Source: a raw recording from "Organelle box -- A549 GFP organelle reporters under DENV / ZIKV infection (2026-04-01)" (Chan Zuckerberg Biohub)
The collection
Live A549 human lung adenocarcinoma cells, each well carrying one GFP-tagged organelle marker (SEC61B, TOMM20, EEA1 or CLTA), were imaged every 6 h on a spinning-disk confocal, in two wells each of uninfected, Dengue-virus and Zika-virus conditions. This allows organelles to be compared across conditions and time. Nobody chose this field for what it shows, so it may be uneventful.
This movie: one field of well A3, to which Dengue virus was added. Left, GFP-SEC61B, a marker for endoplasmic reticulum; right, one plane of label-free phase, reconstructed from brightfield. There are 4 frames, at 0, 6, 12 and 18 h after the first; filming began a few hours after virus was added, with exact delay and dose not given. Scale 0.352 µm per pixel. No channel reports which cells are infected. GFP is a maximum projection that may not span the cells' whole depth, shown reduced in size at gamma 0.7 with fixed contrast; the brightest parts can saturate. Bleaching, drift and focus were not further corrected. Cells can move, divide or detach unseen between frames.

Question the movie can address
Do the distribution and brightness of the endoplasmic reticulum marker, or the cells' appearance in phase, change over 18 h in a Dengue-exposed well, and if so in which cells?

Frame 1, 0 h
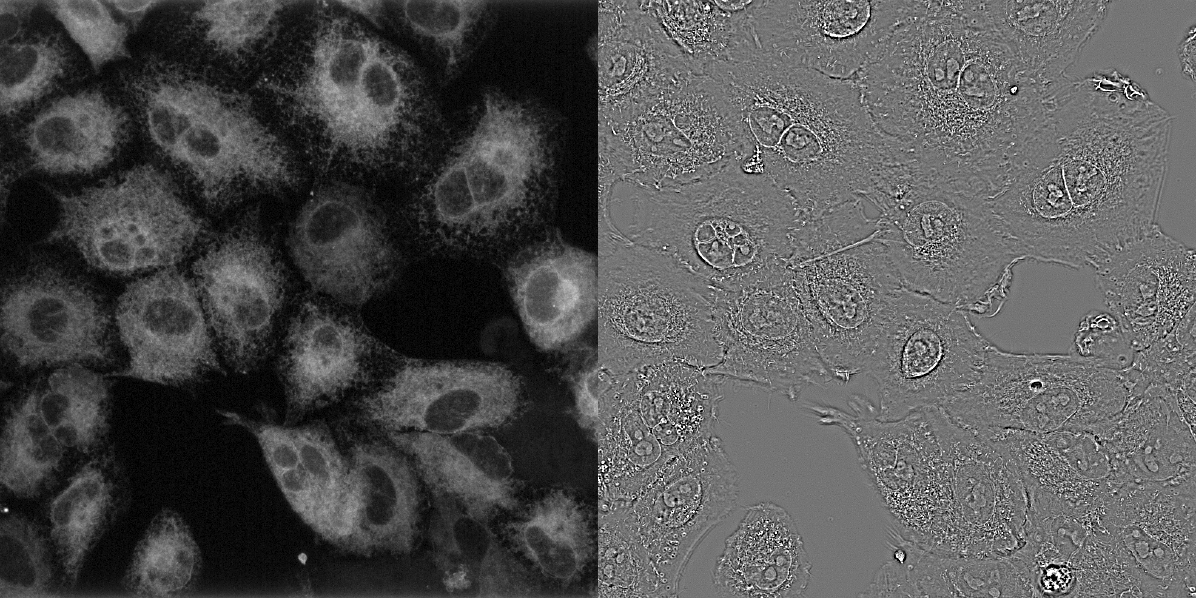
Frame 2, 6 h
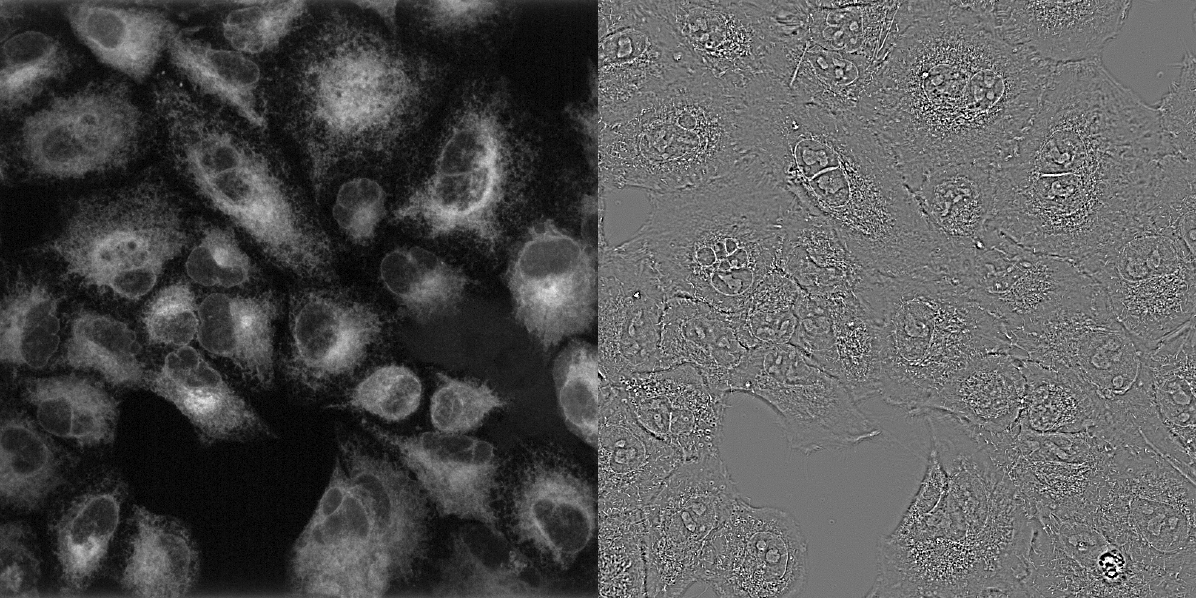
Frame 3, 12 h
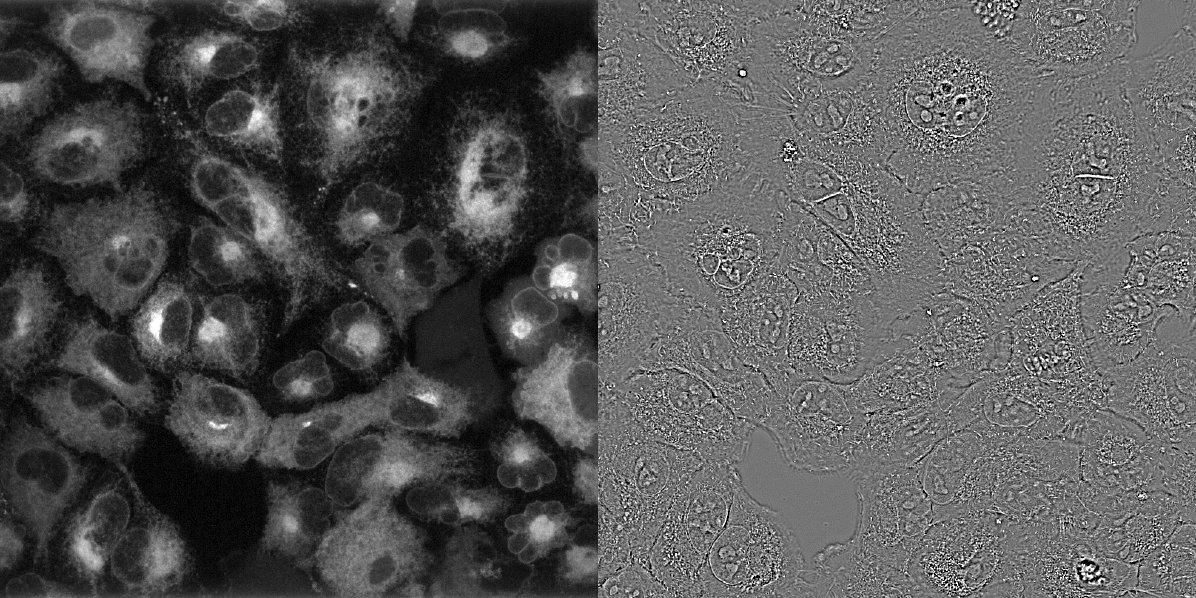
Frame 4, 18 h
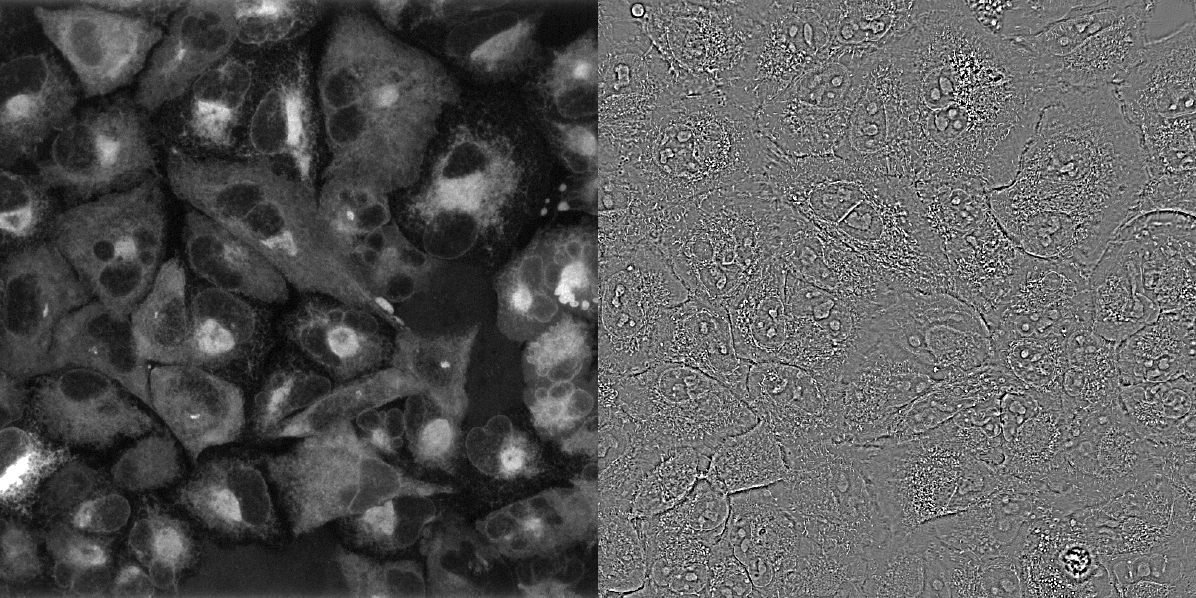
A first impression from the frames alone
Compact juxtanuclear SEC61B masses form, and some have a dim core at 18 h. SEC61B gathers into one sharply edged mass per cell, at the concave side of the nucleus, while the peripheral lace thins and the nuclear rim stays labelled. The masses are common by 12 h. By 18 h the central cell's mass has a bright border and a less bright interior, and a lower-right cell has a small dark point in the middle of its mass. Earlier notes report far smaller masses in uninfected fields. In other work, flaviviruses gather ER into ring-shaped compartments. A dim core could be a centrosome or Golgi around which ER is drawn, or a virus-built region that excludes Sec61. The core is probably real in the central cell; the small point is near the resolution limit.

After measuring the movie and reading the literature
Dengue-exposed cells gather ER beside the nucleus
In three fields from two wells given dengue virus, dense lumps of endoplasmic reticulum appeared beside nuclei over 18 hours (none at the start, 20 to 22 per field at the end, against 1 and 3 in two uninfected fields), a change already described in print for Zika and dengue.

What cannot be tested comes first. The movie has no marker for virus, centrosome, Golgi or microtubules, so cause and mechanism are inferred. The test of whether dim cores belong to infection came out mixed.

The gathering of the endoplasmic reticulum is real. At 0 h GFP-SEC61B is a loose lace; by 12 h many cells carry a dense mass in the hollow of the nucleus, the rim still labelled. Compact masses went 0, 6, 22, 22 over the four frames, and 0, 11, 28, 21 and 0, 6, 20, 21 in two fields of the other dengue well. One Zika field gave 1, 2, 11, 13; two uninfected fields from two wells never exceeded 4. A stricter threshold left at most one per uninfected frame. These are objects per field, not fractions of cells. Uninfected petal nuclei hold a loose ER hub, so cell layout probably sets the place, and exposure the density (inference).

Dim cores exist in the two cells named: 0.73 and 0.71 of the shell, unsaturated. A noise null made no dip above 15%, so noise is excluded. Projection is not: depth overlap can hide cores, and a gap in ER through the depth could pass for one. Strong dips were a minority, 9 of 117 dengue masses against 0 of 6 uninfected, too few to compare. With a looser definition the rates were alike, 11 of 178 dengue, 3 of 41 Zika and 3 of 46 uninfected, and shallow dips were commoner in uninfected ER. Those looser objects include mottled ER, but cores are not shown to be specific. Thinning of the lace is also not shown: median signal fell in the main movie and further in an uninfected field.

The best explanation is the known flavivirus ER compartment. The nearest paper opened, PMC8699624, shows Zika and dengue serotype 2 condensing ER into a compact, mostly ring-shaped viroplasm beside a concave nucleus, with centrosome, microtubules and sometimes Golgi in its core. PMC10754076 shows live convergence of ER clusters into perinuclear compartments containing viral proteins, and PMC9640912 a rise of perinuclear ER in live dengue-infected cells. An ordinary centrosome in an ordinary ER hub remains a rival for the cores.

What is left as new is small: another cell line and marker, and dengue running ahead of Zika, opposite to PMC8699624, with dose and strain not given and one Zika field. The solid-then-hollow order rests on two cells matched by position. The record has no paper and searches found none. The masses are confirmed in all three dengue fields and already known; the cores are real but unspecific so far.

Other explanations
1. Normal perinuclear ER hub in crowded or lobed-nucleus cells. For: uninfected petal-nucleus cells hold a loose hub in the hollow, and dips occur there too. Against: dense masses are rare in uninfected fields at broadly similar 18 h coverage (0.57-0.65 against 0.61-0.74). About 5% as the full account of the masses; it may well set their location, and a centrosome in a normal ER hub could explain some cores without any virus effect.
2. Overexpression or stress aggregates of GFP-SEC61B. For: bright cells with dense ER in uninfected2_3. Against: frequency follows exposure in both DENV wells. About 4%; virus-induced stress could contribute.
3. Artefact (saturation, display, focus, rounding). Contrast is fixed, few masses saturate, and cells stay flat in phase. About 1% for the masses.
4. For the cores: Golgi alone, droplet or vacuole, or a viral subregion depleted of Sec61. Together about 40%, not separable here.

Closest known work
PMC8699624 (opened at passages): nearest. ZIKV, and DENV-2 in Fig 1g by its caption, condense ER into a compact juxtanuclear mass, toroidal in 60% and spherical in 19% of ZIKV-infected cells at 24 h, with a concave nucleus and centrosome, microtubules and sometimes Golgi in the core. Same: single mass, nuclear concavity, dim core. Differs: SNB19 cells, immunofluorescence with calnexin/KDEL, DENV mature at 48 h; here live A549, GFP-SEC61B, DENV ahead of ZIKV, strong cores in only 9 of 117 DENV masses.
PMC10754076 (opened at passages): live super-resolution HeLa imaging of ER clusters converging in perinuclear compartments containing viral NS proteins, DENV similar. It reports independence from microtubules, in tension with PMC8699624. Differs in marker and cell; the passages read did not describe a core.
PMC9640912 (opened at passages): perinuclear ER signal rises over 20 h in live DENV-infected U2OS, not in mock. Differs: plasmid ER reporter, intensity only.
PMC13517270 (abstract opening only, not opened): ZIKV NS3 drives a replication-compartment-like structure.
Left as new: only the cell line and marker, plus an untested DENV-before-ZIKV order.

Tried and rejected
A 1.6x threshold counted 27-31 objects even in uninfected fields at 18 h, so it does not separate conditions; used again to get more uninfected hubs, it removed the apparent specificity of dim cores. Lace thinning, as median foreground, did not separate conditions. Signal share of the brightest 5% rose 0.114 to 0.158 in main and 0.124 to about 0.16 in both other DENV fields, but only 0.138 to 0.143 in ZIKV, and was flat or falling in uninfected fields. A folder 'other9', not opened by me, behaves like an uninfected field but could not be viewed and is not counted. DENV1_6 was not opened. An earlier draft gave 2 of 7 flagged uninfected masses; the right figure for the two opened fields is 2 of 6 (>15% dip). In phase the lower-right mass is ringed by granules at 12 h, by eye, in one cell.

